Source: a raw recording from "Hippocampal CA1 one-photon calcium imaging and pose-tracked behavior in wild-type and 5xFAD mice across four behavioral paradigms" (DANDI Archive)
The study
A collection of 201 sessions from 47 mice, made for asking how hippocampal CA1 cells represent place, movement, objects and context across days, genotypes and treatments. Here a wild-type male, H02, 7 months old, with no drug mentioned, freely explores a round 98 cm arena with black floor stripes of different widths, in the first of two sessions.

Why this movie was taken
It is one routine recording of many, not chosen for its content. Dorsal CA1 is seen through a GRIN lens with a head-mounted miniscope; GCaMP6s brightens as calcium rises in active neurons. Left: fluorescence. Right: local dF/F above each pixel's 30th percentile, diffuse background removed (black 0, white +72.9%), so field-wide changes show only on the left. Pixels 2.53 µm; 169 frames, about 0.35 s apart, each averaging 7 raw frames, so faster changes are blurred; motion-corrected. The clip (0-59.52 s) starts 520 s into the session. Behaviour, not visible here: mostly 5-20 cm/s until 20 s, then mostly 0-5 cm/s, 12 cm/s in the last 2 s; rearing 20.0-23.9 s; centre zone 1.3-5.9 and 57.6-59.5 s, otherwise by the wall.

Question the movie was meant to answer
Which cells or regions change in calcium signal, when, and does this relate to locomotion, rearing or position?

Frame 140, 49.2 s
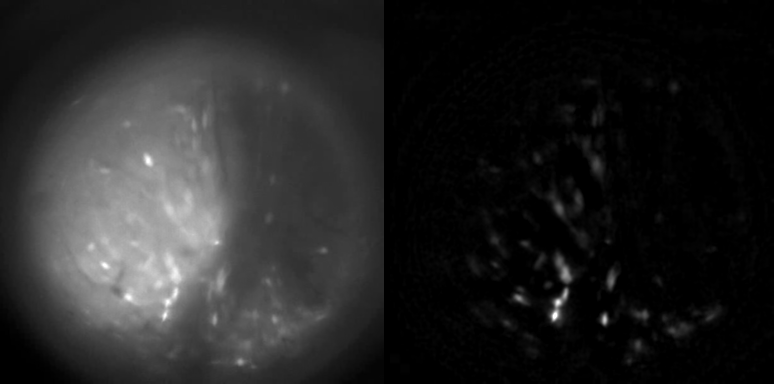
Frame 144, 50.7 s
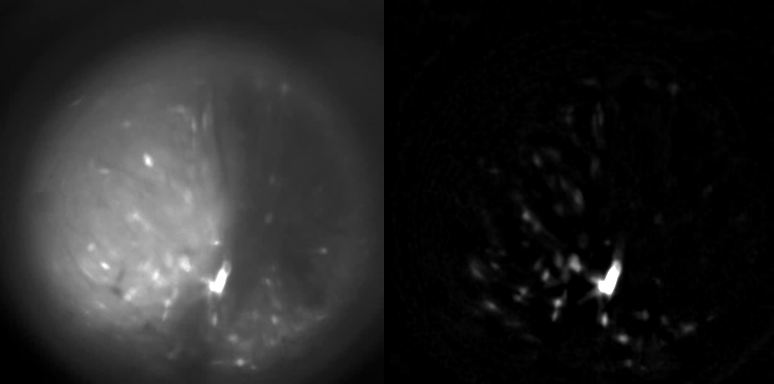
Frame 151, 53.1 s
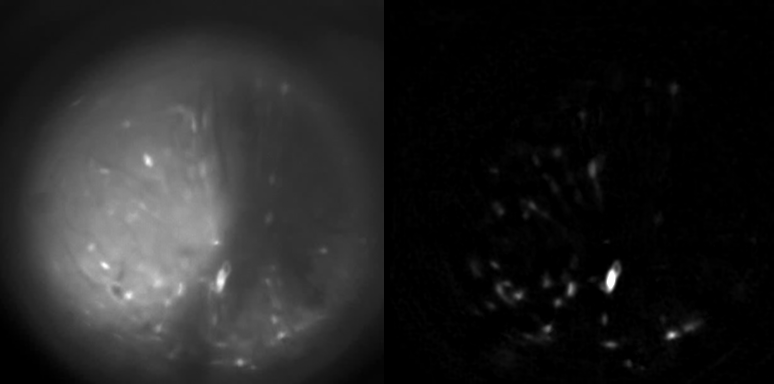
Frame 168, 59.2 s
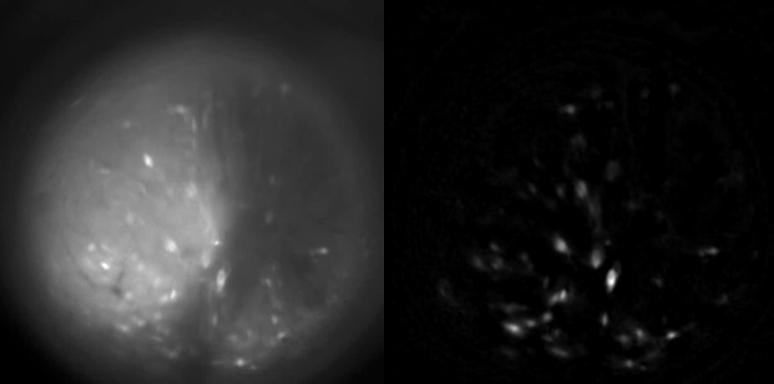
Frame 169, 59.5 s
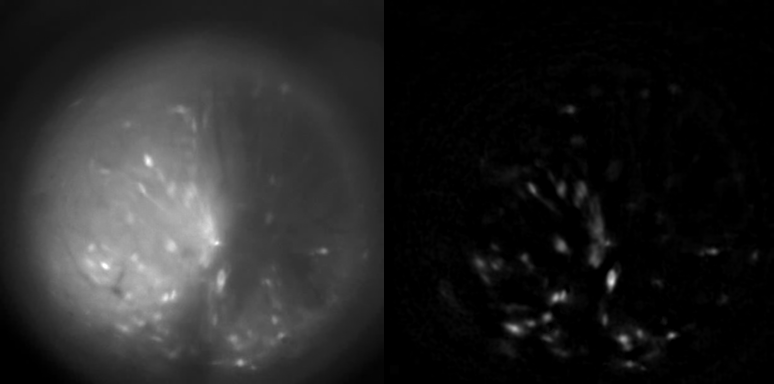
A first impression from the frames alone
One neuron surges with its fine processes filled and stays elevated to the end, after weaker firing at the same site. Seen: the signal passes the display limit at 49.6-50.0 s with a tapering tail and fanned short processes. The processes recede by about 52 s, the fan and glare return near 54 s, and the soma is still bright at 59.5 s. The same site was weakly active at 43.9 s and strong at 46 s, and an elongated cell there also seems lit at 16.3 and 34.0 s. So the surge looks like the largest of several recurrences. Known: complex-spike bursts and dendritic plateaus give unusually large calcium signals, and plateaus can create CA1 place fields. Inference: this could be an escalating burst series or a plateau that changes the cell's later tuning. Overlap of at least two neighbours, indicator saturation and a small focus shift are alternatives. The mouse was mostly slow by the wall.

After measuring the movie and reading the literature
A strong burst in one memory-region brain cell
One spot in the hippocampus gave the largest flash in this minute of recording; measurement shows two clear bursts and a small third one, each fading, not one long surge, and the matching spot gave a flash of similar shape, about half as large and much shorter, a week later.

What could not be tested comes first. Spikes, voltage, unaveraged frames, the rest of the session and later spatial tuning were not available, so mechanism and consequence are inference. The claims concern one site in one mouse.

In this minute of CA1 imaging, an elongated cell on the border between the bright and dim halves gives the largest flash in the field: 290 clipped pixels, side lobe included, against 93 for the next. It starts between frames 141 and 142 without image shift or refocus.

The first reader's single surge that stays elevated is mainly a display effect. The cell's centre is clipped from 50.0 to about 58 s. On its unclipped rim the signal rises within about one second, decays, rises about half as much at 54.2 s, a little at about 56 s, and ends about 11% of its peak rise above the level just before. It is 2.9 times the event at 46.1 s, while those at 16, 33 and 43.9 s are alike. The escalation spans three events and reverses.

Two lower neighbours, one of them bright at 16.3 s, are separate cells. The side lobe keeps a ratio of 1.01-1.06 to the rim in 5 of 8 events, and the ring 0.38-0.50 in 7 of 8. Only 1 of 600 control pairs matches the side lobe's correlation, though the tail's does not beat its control. After the 50 s burst, and in the event a week later, the lobe and fan fade faster than the soma, which glare would not do. Against this, they do not fade faster after the 54.2 s burst, and NMF splits the lobe off. I favour one cell with its own processes; two co-firing cells remain possible.

A matching site in the same mouse a week later, found by position and shape, gives one event of the same form, half the size and far shorter: 1 of 3 movies, with the other two unable to test it. Such long events are uncommon: 2 of 97 sites here, 1 of 88 there.

The mouse moved at 1-4 cm/s by the wall. A burst train read by a slow indicator explains the data; a sub-second plateau inside a burst cannot be excluded. The plasticity reading is untested. In the nearest paper opened, PMC12483510, large CA1 transients may or may not precede a place field, so size alone carries little weight. Neither the record nor any source paper found mentions the event. What is left as new is one more example, so I score it low.

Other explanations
1. Burst containing a dendritic plateau (subtype of the best explanation, 0.3, overlapping). For: largest event in the clip, processes seen. Against: ratios show no extra process signal at 50 s (side 1.01, ring 0.44). Not testable with calcium at 0.35 s.
2. Two or more co-firing neurons, the lobe or ring being a neighbour (0.2). For: distinct shapes, different decay after the 50 s burst, 3 of 8 side ratios off. Against: side correlation 1 of 600, the same relation in S2.
3. Plateau that changes later tuning (0.03). Test cannot be run: 1-4 cm/s by the wall, about 20 s of session left after the clip by the stated frame numbers, S2 has a different floor.
4. Focus, motion or glare alone (under 0.03). Against: checks. Glare may add to fan and tail.
5. Viral-indicator microwave (0.02). Known waves are 200-300 µm and travel. Nearby rising pixels at the 83rd percentile of frames, raised but not exceptional.
6. Sick or indicator-filled cell (0.03). Against: decays, and the site is active a week later.

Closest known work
Nearest, opened by passages: PMC12483510, CA1 GCaMP6s two-photon. Large somatic transients accompany new place fields, but in about a quarter of sessions an even larger solitary one made none. Same: isolated, unusually large transients in a CA1 cell. Differs: head-fixed running, position-resolved. New here: nothing beyond one more example, in a nearly still, freely moving mouse, without a tuning test.
PMC13247236 (opened by passages): large plateau-like somatic events precede odor fields in CA1. Same: large single-cell event. Differs: task, indicator, later tuning shown.
PMC11265795 (opened by passages): viral microwaves; used as a rival, does not match.
PMC6974354 (not opened): soma-dendrite GCaMP6s coupling in cortical layer 5.
PMC8775446 (not opened): miniscope CA1 place cells in freely exploring mice.

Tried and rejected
- Soma-centre trace and dF/F for amplitude: clipped, replaced by the soma rim.
- NMF with clipped pixels masked: splits the side lobe from the soma. This goes against a single cell; different decay alone could cause it, so it is not decisive. It separated the two lower neighbours as a positive control.
- Decay fractions without background correction: replaced by a check.
- My earlier wording that long events are routine in this mouse: withdrawn after counting.
- Decay fits in other cells: clipped, unused.
- H14 and H06 blob sizes: not comparable.
- Can processing have produced it? Clipping produced the flat top. Averaging 7 frames hides sub-0.35 s structure, so one upstroke may be several bursts. The right panel baselines each pixel within this clip, and the excerpt ends before full decay. One-photon light mixes depths, so projection could merge stacked cells. None of these creates the rise, which is on the left panel too.

